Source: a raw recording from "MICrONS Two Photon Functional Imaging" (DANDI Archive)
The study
Excitatory neurons in about a cubic millimetre of one male mouse's visual cortex (75-81 days old), where the primary visual area meets three higher visual areas, were imaged over several days; the same tissue was later reconstructed by electron microscopy, to relate visual responses to synaptic wiring.

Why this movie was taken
It is one of many routine recordings, not chosen for what it shows, and may be uneventful. The mouse is awake and head-fixed on a treadmill, with the screen in its left visual field. Single panel, two-photon fluorescence: GCaMP6 in excitatory neurons, brighter as calcium rises with firing. One plane 350 µm deep (field 5 of 8), 1100 x 620 µm, 2.5 µm per pixel; 188 frames over 59.38 s, about 0.32 s apart, each averaging 2 raw frames, lightly smoothed, fixed contrast, no motion or bleaching correction; may be rotated or mirrored. Screen: wavy stripes to 3.8 s; rendered 3D scenes 3.9-13.9 and 14.0-23.9 s; sports videos 24.0-34.0 and 34.1-44.1 s; 3D scene 44.2-54.1 s; film excerpt from 54.2 s. The treadmill stayed near 0 cm/s; pupil radius (3 s means) ranged from 32 to 63 camera pixels, largest at about 30-45 s. Area borders are not marked.

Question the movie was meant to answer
Which neurons in this plane change in brightness, when, and does this relate to the screen content or the animal's state?

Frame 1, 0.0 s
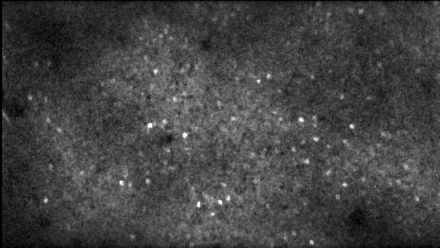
This plane crosses excitatory neurons of the mouse visual cortex at a depth that is probably lower layer 2/3 or upper layer 4. In other studies, such cells combine thalamic or local feedforward input with recurrent excitation, inhibition and arousal-related modulation, and each fires for only a narrow set of visual features. Spikes open voltage-gated calcium channels, and GCaMP6 in the cytoplasm reports the calcium entry, rising within a fraction of a second and decaying more slowly, so each bright soma summarises its recent firing. The changing screen content will test which cells prefer which scenes, while pupil size tracks arousal in an animal that is hardly running.

As the wavy stripes play, the population looks sparsely active: a few dozen somata stand out, including a small cluster in the lower part of the close-up, while most neurons barely rise above the neuropil, the mesh of dendrites and axons whose pooled calcium gives the diffuse haze. The haze is uneven, which could reflect local activity, expression or optical access. Blood vessels, in the plane or shadowing it from above, probably leave the dark patches. One frame cannot separate firing cells from those with high resting calcium or strong indicator expression; only later dimming or brightening will.

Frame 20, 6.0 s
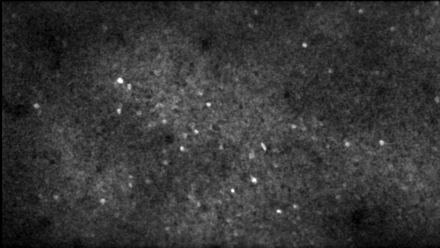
The population is handing its activity from one small set of neurons to another, in two steps. Most somata that were bright at the start dim within about 3 s, including the cluster low in the close-up, so their brightness reflected recent firing rather than fixed indicator expression. Because they fade while the stripes are still playing, the scene change cannot be the cause; their firing probably fell as the stripe pattern changed or they adapted, leaving calcium to be pumped out. One soma beside the dark, probably vascular patch fades more slowly, perhaps because it kept spiking.

The new set is tied more closely to the switch to the 3D scene at 3.9 s. A very bright soma with two dimmer neighbours, the strongest of them, lights up by 4.4 s, about half a second later, and others follow by 4.8-5.1 s, until the lit cells are largely different ones. That lag leaves room for visual transmission, spiking and the indicator's rise, so the new images probably drive it. The neuropil hardly changes, so this is a swap of selected cells and not a general rise. Different feature preferences, probably sharpened by local inhibition, would explain the turnover, but one presentation cannot establish tuning.

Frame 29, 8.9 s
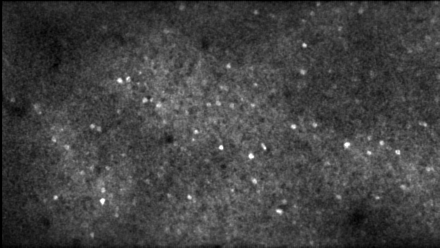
The network is recruiting a second, broader group of neurons in the middle of the 3D scene, with no clip change to trigger it. From 6.0 to about 7.9 s much of the earlier group decays: the very bright soma and its two dimmer neighbours fade, as expected when spiking slows and calcium is cleared. One soma low in the close-up leads the next group, climbing from about 5.7 s to become very bright by 7.6 s, so it probably fires repeatedly. Between 7.9 and 8.9 s the number of lit somata nearly doubles across the plane, among them a different cell beside the fading bright one, which itself partly recovers.

The neuropil haze rises with them, by about 30% and by a similar amount on the left, centre and right, so axons and dendrites over about a millimetre become more active together. In other work, neuropil calcium in this cortex is also far more coherent over distance than that of cell bodies [PMC5519560]. The near-synchronous onset suggests a shared drive, perhaps motion or a new object within the scene, an eye movement shifting the image across receptive fields, or a brief arousal change. Most cells stay dim, so the drive is effective only in some neurons.

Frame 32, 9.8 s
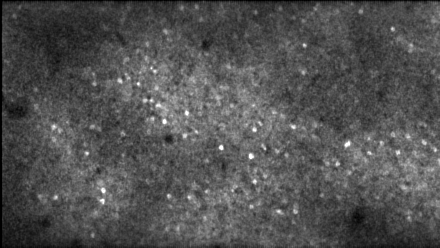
The network is still changing its active set mid-scene, and the new cells join one after another instead of all at once. In the close-up, a soma above and to one side of the round dark patch switches on by 9.2 s. A second, nearer the patch, and a third on the far side of the field follow by 9.5 s, and a dimmer one beside the patch by 9.8 s. Such staggered onsets fit neurons with different receptive fields or preferences being reached in turn as the scene moves, though recurrent excitation or eye movements could also contribute.

Two very bright somata stay lit, probably through continued spiking, while an elongated one and a bright pair nearer the top fade. The neuropil brightens by a quarter or more across the whole plane, most in the central and right-hand patches, suggesting that axonal and dendritic activity keeps building with the recruitment. Some dark, probably vascular, profiles lengthen or sharpen from 9.2 s. A slight depth change could add to dim changes, but it would not switch on scattered cells in turn while others fade.

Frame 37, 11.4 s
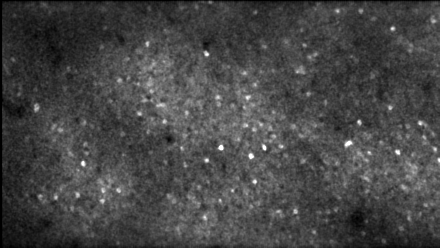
The network keeps turning over its active set within the same 3D scene, and recruitment peaks and levels off while the shared neuropil activity is already falling. From about 10.5 s, the elongated soma beside the two persistent ones lights up strongly. A soma below them and another bordering the upper dark profile follow, reaching high brightness by 10.8-11.1 s, while a cell on the far left jumps up only at 11.1 s. Meanwhile the neurons around the round dark patch that joined at 9.2-9.8 s mostly fade over about a second, consistent with slowed spiking and calcium clearance. Roughly as many cells are lit as at 9.8 s, with a few more of them very bright.

One persistent soma dims slightly and then recovers by 11.4 s, suggesting renewed spiking rather than slow decay. The neuropil, brightest near 10.2 s, loses about a fifth of its brightness across the plane as these somata rise, so pooled local activity is probably falling while selected cells receive effective drive. Scene motion or an eye movement could cause this. A small depth shift might add to the dimming, but opposite changes in nearby cells argue against it as the main cause.

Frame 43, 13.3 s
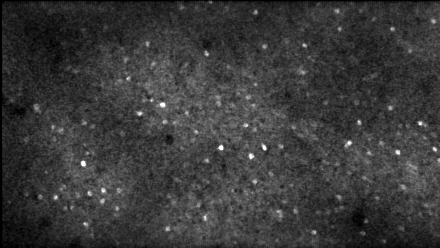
The network's shared activity is winding down late in the 3D scene, while a small set of neurons keeps firing. The neuropil haze weakens from about 12 s over much of the plane, most clearly in the central patch, so pooled axonal and dendritic calcium is probably falling as the common drive subsides. A slight depth shift could contribute, but individual neurons still change in opposite directions.

Above the three persistent somata, one cell jumps up by 11.7 s, holds until about 12.1 s, then decays over the next second, as expected from a short burst followed by calcium clearance. Another, above the round dark patch, rises from 12.1 s and remains bright, suggesting renewed or continuing spikes. A soma toward the far left also strengthens by about 12.7 s. The persistent trio stays lit, probably through sustained input or repeated bursts. These changes precede the 13.9 s clip switch, so they may follow scene content, eye movements or internal state.

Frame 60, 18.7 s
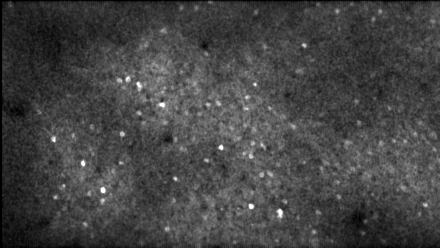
The network passes through a quieter spell after the switch to the second 3D scene at 14.0 s, then recruits a fresh set of neurons well into that scene. The switch itself barely disturbs the active set. A few cells, including one below the round dark patch, do appear around this time, but they are already lit by 13.7 s, so they belong to the end of the old scene and the new images cannot have started them. Many somata lit at 13.3 s, especially the scattered group on the right side of the field, fade by about 16.8 s, as expected if the new scene no longer drives them. Two others, at the lower left and lower centre, strengthen over the next few seconds. Both screens show rendered 3D scenes, so the change may have offered these neurons little that was new.

Between 17.8 and 18.7 s, several somata at the upper left of the active central region, one at the far left and one low in the centre brighten as the neuropil rises across the plane, suggesting shared input from scene motion, gaze or arousal.

The trio has split: two members dim over about 4 s, probably as firing tapers, while the third stays bright across both scenes. Broad tuning, internal drive or high baseline calcium could explain that persistence.

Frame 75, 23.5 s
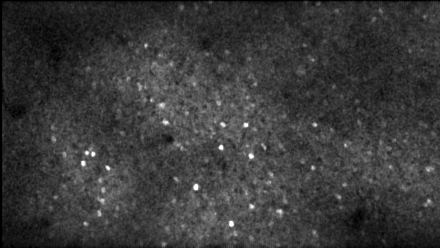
The network's shared activation, which was building at 18.7 s, spreads and then collapses within the second 3D scene, leaving sparse, strong firing in a new set of neurons. Neuropil and many somata brighten in the left, central and right-hand patches together, peaking around 20-21 s. The haze then falls through 23.5 s, so pooled axonal and dendritic activity is probably subsiding. A drive shared across the plane, from scene motion, gaze or arousal, would fit; a depth shift could add to the dimming.

Individual neurons again follow their own courses. In the close-up, one soma switches on by 20.3 s and stays lit. Two adjacent cells then join in turn, by 21.9 and 22.9 s, beside a neuron that stays bright throughout. Meanwhile the far-left soma and a lower one fade over 2-3 s, consistent with calcium clearance as spiking slows. Two central neurons become very bright by 22.9 s as the haze wanes, so they probably receive selective input. All this precedes the 23.9 s switch.

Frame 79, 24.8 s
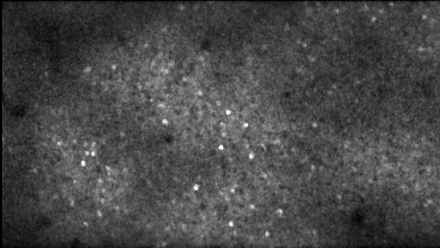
The network responds to the first sports clip, which starts at 24.0 s, by recruiting new neurons while the old scene's activity drains away. The neuropil is already a little brighter across the plane at 24.5 s, and by 24.8 s it stands about 30% above its level at the switch, when scattered somata light up together. They include a strong one between the persistent bright cells, a dimmer one low in the close-up, and others at the upper left, far left and upper right. A lag of 0.5-0.8 s allows for visual transmission, spiking and the indicator's rise, so the new images or motion probably drive this; a gaze or arousal shift remains possible.

A soma above the round dark patch fades until 24.5 s, then rebrightens, suggesting renewed spikes. Its neighbour toward the centre keeps fading, and several very bright cells dim slowly, as expected when calcium is cleared after firing slows. Such opposite changes argue against a depth shift as the main cause.

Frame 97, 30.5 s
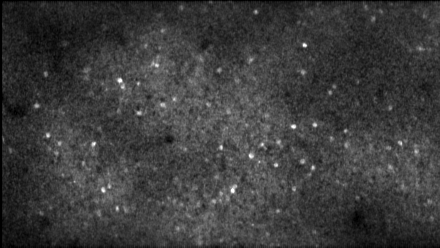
The first sports clip keeps driving a relay through the network: cells lit just after its onset fall silent, and others take over for a second or several. The strong soma above the round dark patch fades by about 27.6 s, as do most of the left-hand cluster and the brightest cell low in the close-up, consistent with calcium clearance as spiking slows. One new neuron near the persistent bright cells rises by 25.7 s, stays bright until 28.6 s, then dims. Another, toward the upper left, switches on by 27.6 s and remains bright, so it probably keeps firing.

From 28.6 s recruitment moves to the right of centre, where two neighbours and then several scattered somata brighten by 29.5 s, and a cell that had dimmed relights. Meanwhile the neuropil haze weakens, so pooled activity probably falls as selected cells fire. Changing motion in the clip or gaze could explain this. The pupil is largest from about 30 s, too late to have started most of these changes, though arousal may already have been rising.

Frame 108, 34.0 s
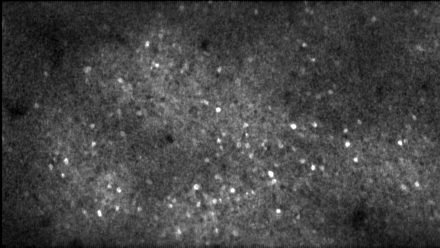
The network falls briefly quiet, then re-ignites with a largely different set of neurons before the first sports clip ends. From 30.5 to 31.8 s most bright somata dim together, including the pair at the upper left, as expected if a shared drive lapses and calcium is cleared. A dark vascular profile lengthens around then, so a slight depth shift may add to this dimming.

Recruitment then builds over about 2 s. A few cells brighten by 32.4 s, and a soma near the top of the close-up jumps from near background to very bright by 32.7 s and stays lit, probably through a burst followed by continued spiking. By 33.3 s neuropil and scattered somata brighten across the plane, and one cell that had dimmed relights. At 34.0 s another soma appears beside one already active. One lower neuron stays bright throughout.

The 34.1 s switch cannot have caused this; clip motion or gaze could, and the large pupil suggests that arousal may amplify responses, though it does not explain which cells join.

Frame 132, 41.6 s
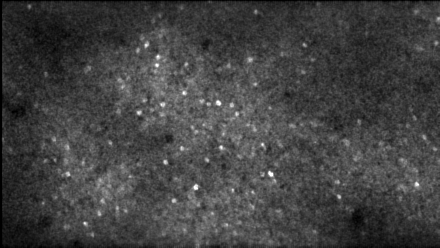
The second sports clip, which starts at 34.1 s, does not reset the network at once; the active set is replaced over several seconds. Most cells lit before the switch are still bright at 37.2 s, about 3 s later, so many of them probably keep firing, since somata that stop typically lose half their brightness in about 2 s here. New neighbours join them, perhaps driven by the new images, and recruitment builds to a maximum near 37.5 s.

The bright soma near the top of the close-up fades by 37.8 s, as do many right-hand somata by about 39-40 s. Meanwhile a lower-left cluster peaks around 37.8 s before dimming, and two cells beside the faded top soma switch on by 39.1 s. One stays bright while the other decays by 41.6 s. Two strong lower cells dim and relight at different times, suggesting separate bouts of spiking.

A further shared wave follows: the neuropil brightens across the plane to a peak at 40.6 s even though fewer somata are lit than at 37.5 s. By 41.6 s it has weakened again and firing looks sparser, so pooled drive has probably fallen. The pupil is large throughout, so arousal alone cannot explain this turnover; clip content, gaze or adaptation could.

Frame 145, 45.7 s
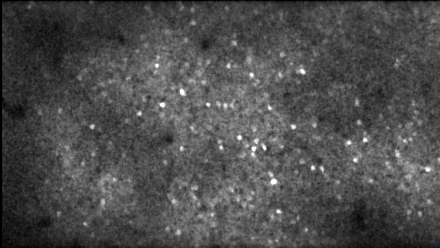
The network winds down through the end of the second sports clip, then responds to the new 3D scene, which starts at 44.2 s, with one of the clearest scene-linked recruitments so far. Up to 43.8 s most bright somata dim, as expected when spiking slows and calcium is cleared; one lower neuron switches on by 42.2 s but fades in part too. At 44.5 s few new somata have lit. By 44.8 s, 0.6 s after the switch, a tight central cluster and scattered right-hand somata brighten together, a lag similar to that after the 24.0 s switch, so the new images probably supply the shared drive. The neuropil rises with them over the centre and right, but the left-hand patch follows only by 45.7 s, so different parts of this plane, perhaps with different receptive fields, are probably reached at different moments.

The faded lower neuron relights strongly while its partner stays dim, and an elongated soma joins the cluster only by 45.7 s, suggesting different preferences or later input. One cell near the top brightens faintly by 43.8 s, before the switch, so the scene did not start every response. A gaze shift could contribute. Such selective, staggered recruitment argues against a depth shift as the main cause.

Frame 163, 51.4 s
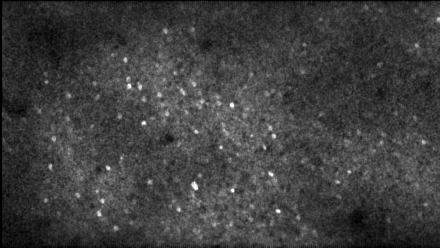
The network spreads the 3D scene's activation into a different set of neurons, reaches its broadest recruitment so far, then loses the shared drive abruptly before the scene ends. From 46.7 s many right-hand somata and most of the tight central cluster fade, while upper-left and lower-left groups strengthen by 47.6-48.6 s. The neuropil dips near 47 s but climbs again to a new maximum near 50.2 s, then loses almost a third of its brightness across the plane by 51.4 s, so pooled axonal and dendritic activity probably collapses within about a second.

Neighbouring neurons hand over firing. The strong lower neuron dims by 48.6 s as its formerly dim partner brightens and holds, so the two probably prefer different moments of the scene. A large profile jumps from faint at 47.3 s to the brightest in the close-up by 48.6 s. It is two touching somata, since one lights first, the other joins, and their later decays differ: one fades from about 49 s while its neighbour stays very bright, suggesting separate firing in adjacent cells. Cells near the central cluster brighten by 50.2-50.5 s, at the height of the haze, so they join the shared wave. With no clip switch here, scene motion, gaze, adaptation or waning arousal could explain these changes.

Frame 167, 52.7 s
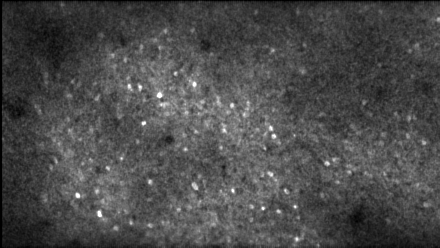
The network re-ignites late in the 3D scene, handing activity to a new set of neurons as the shared drive that had been subsiding returns. Neuropil brightens again from about 52.1 s, most clearly in the central and lower-left regions, so pooled axonal and dendritic calcium is probably rising. In the close-up, two lower-left somata strengthen together by 52.1 s and stay lit. A cell near the top, which had been moderately bright since about 50.5 s and was fading, jumps to very bright at 52.4 s and holds, as expected from a renewed burst followed by continued spiking. Several small somata at the lower right of the active region follow by 52.4-52.7 s.

Meanwhile the large profile that dominated at 51.4 s dims over about a second, as does a bright central soma, consistent with calcium clearance after firing slows. One soma above the round dark patch stays bright throughout. A small dark profile emerging by 52.7 s suggests a slight depth shift, which could contribute to some of the dimming. The clip switch comes only at 54.1 s, so scene motion, gaze or arousal probably drives this.

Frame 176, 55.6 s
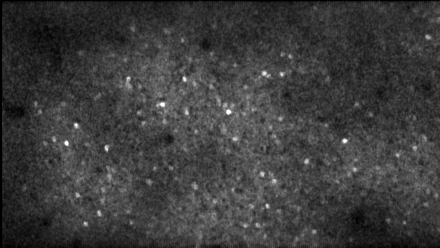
The network answers the film excerpt, which starts at 54.1 s, by recruiting a new set of neurons on top of a handover already under way. Before the switch, three somata above the round dark patch light up by 53.3 s. One becomes the brightest in the close-up by 53.7 s and holds across the switch, so its firing began with the old scene or an internal drive. Its upper-left counterpart brightens as the cell just above it fades.

By 54.6 s, a group near the upper right of the close-up, three somata toward the far left and several on the right side brighten together within a single frame, the most abrupt recruitment so far, and the neuropil rises by about a fifth across the whole plane. This lag of about 0.5 s resembles those after the 24.0 and 44.2 s switches, so the new images probably supply the drive, though gaze could contribute. The haze then weakens by 55.6 s while many recruited cells stay lit, suggesting a brief shared onset response followed by more selective firing. The lower-left pair fades, consistent with calcium clearance.

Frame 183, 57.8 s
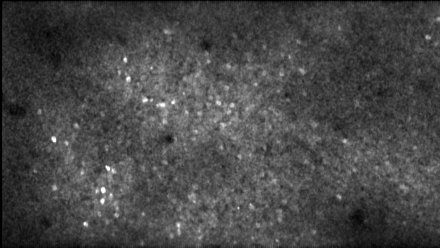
The network lets the film's onset activity drain away and then recruits again without a clip switch, most strongly in a cluster of neurons on the left. Most cells recruited at 54.6 s, including the right-hand group and those near the upper right of the close-up, fade by about 57.2 s. The bright central soma holds until 56.5 s and then drops, as expected when spiking slows and calcium is cleared.

Meanwhile one lower-left neuron jumps from faint at 55.9 s to very bright at 56.2 s and stays lit, suggesting a strong burst followed by continued spiking. A far-left soma strengthens over the same time as its two neighbours fade. By 57.5-57.8 s, the lower-left neuron's neighbours, somata flanking the persistent cell above the round dark patch and one at the upper left join. The neuropil rises by about a third across the whole plane in these two frames, and dimmer cells in the centre and on the right begin to light too, so the late wave is shared even though its brightest members are clustered.

That clustering suggests stronger input to neurons with nearby receptive fields, perhaps from local film motion or gaze, with recurrent excitation possibly helping. A change in arousal could supply the shared part. Opposite changes in neighbours argue against focus drift.

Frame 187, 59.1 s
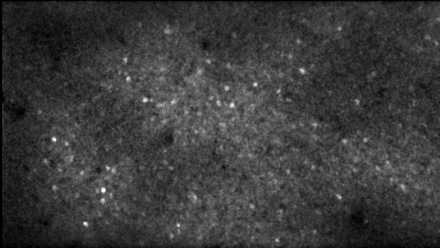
The network lets the shared wave of 57.8 s subside, and the balance of activity moves from the left-hand cluster toward the centre and right while the film excerpt continues. Two central somata switch on by 58.1 s and a neighbour strengthens by 58.4 s; a few right-hand cells join from 58.1 s, and one toward the upper right brightens by 59.1 s. Meanwhile the persistent soma above the round dark patch, the lower-left group and the far-left neuron dim over about a second, probably as spiking slows and calcium is cleared. The brightest lower-left neuron stays lit, so it probably keeps firing.

The haze loses about a fifth of its brightness across the plane, so pooled activity probably falls. The round dark patch widens and a small dark profile sharpens beside the lower-left pair, so a slight depth shift may add to the dimming there, though not to the new central firing.

Across the movie, the active set changed most sharply at four of the six switches, at 3.9, 24.0, 44.2 and 54.1 s, yet much turnover came mid-clip. Without repeats or eye tracking, clip content, gaze and internal state cannot be separated.

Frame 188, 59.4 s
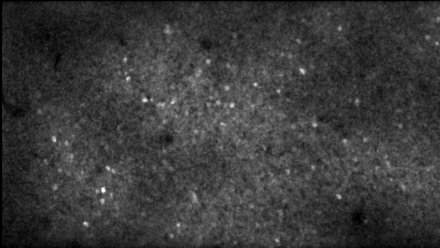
The network's active set hardly changes in this last third of a second. The brightest lower-left neuron and most central and right-hand somata stay lit, as expected when calcium decays over a second or more. The far-left soma dims further, and only a few faint cells brighten, none by enough to mark a new burst. The neuropil holds at the level it had reached after the late wave subsided.

Several vascular profiles look sharper than in the frame before, notably an elongated one at the upper left and a branch at the far-left edge. These outlines have come and gone earlier too, and passing blood cells or a depth movement smaller than a cell body, from breathing or posture, could sharpen them. They give no reason to think that the imaged cells have been exchanged. With the film still playing, this frame adds no clear visual response.

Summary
Excitatory neurons in this cortical plane combine visual input with recurrent and state-dependent input. GCaMP6 shows their recent firing as calcium rises quickly and then clears, with half the brightness typically lost in about 2 s. Activity is sparse: of nearly 600 somata that light up at some point, about 20 to 120 are bright at once, and the active set is repeatedly replaced. Most cells bright at 0.0 s fade within about 3 s, a new set lights by 4.4 s, just after the first 3D scene begins, and a broader one builds at 8-11 s. Shared activation, with raised neuropil, peaks around 20-21 s and then gives way to sparse, strong firing. The first sports clip recruits cells by 24.8 s, followed by a relay, a lull near 31.8 s and re-ignition by 33-34 s. The second clip leaves the set largely intact, with recruitment peaking near 37.5 s and neuropil near 40.6 s. Activity winds down to about 44 s and returns with the 3D scene by 44.8 s, building to the broadest activation of the movie at 48-50 s. It drops by 51.4 s, returns near 52.7 s, and responds to the film by 54.6 s. A late plane-wide wave at 57.8 s is strongest on the left and then subsides.

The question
Partly answered. Individual neurons clearly change: the bright sets at 0.0, 13.3, 30.5, 52.7 and 59.4 s share few cells, often with neighbours changing oppositely. Screen content very probably contributes. The active set changes more around clip switches than at shifted times (p<0.001 in this movie), most sharply at 3.9, 24.0, 44.2 and 54.1 s, with lags of about 0.5-0.8 s. Two of five other recordings from this mouse show the same effect clearly, one weakly and two not. The 14.0 and 34.1 s switches hardly disturb the active set, and much turnover is mid-clip. Arousal is unresolved: neuropil brightness does not follow pupil size across 3 s bins, and lulls near 31.8 and 43.8 s fall while the pupil is large, so arousal alone does not explain the changes. Running cannot be tested. Single presentations and unknown gaze prevent firm attribution, and small depth movements cannot be excluded for dim changes.

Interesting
First, some neurons return under different content. A lower-left soma is bright at 13.3, 30.5 and 59.4 s, in a 3D scene, sports and film. It could prefer a shared feature, such as a motion direction, or follow internal state. I am confident of the recurrence, but not of the cause. Repeated clips with eye tracking would test it.

Second, the neuropil rises and falls almost in unison over about a millimetre while somata follow their own courses, and haze fell while selected cells brightened near 11 and 23 s. In other work neuropil is also far more coherent over distance than cell bodies [PMC5519560]. Shared input may give way to selective firing, perhaps through inhibition. Confidence is moderate, since out-of-focus light or depth movement could add to the haze. Recording axonal input and interneurons, with a structural reference label, would help.

Third, adjacent neurons hand over firing, as a lower pair does by 48.6 s, and two touching somata light and fade separately at 47.6-52 s. They might have different preferences despite sharing input, or inhibit each other indirectly. The handover is clear, but its mechanism is a guess. Tuning over repeats, then tracing both cells in the matched electron microscopy volume, would test this.

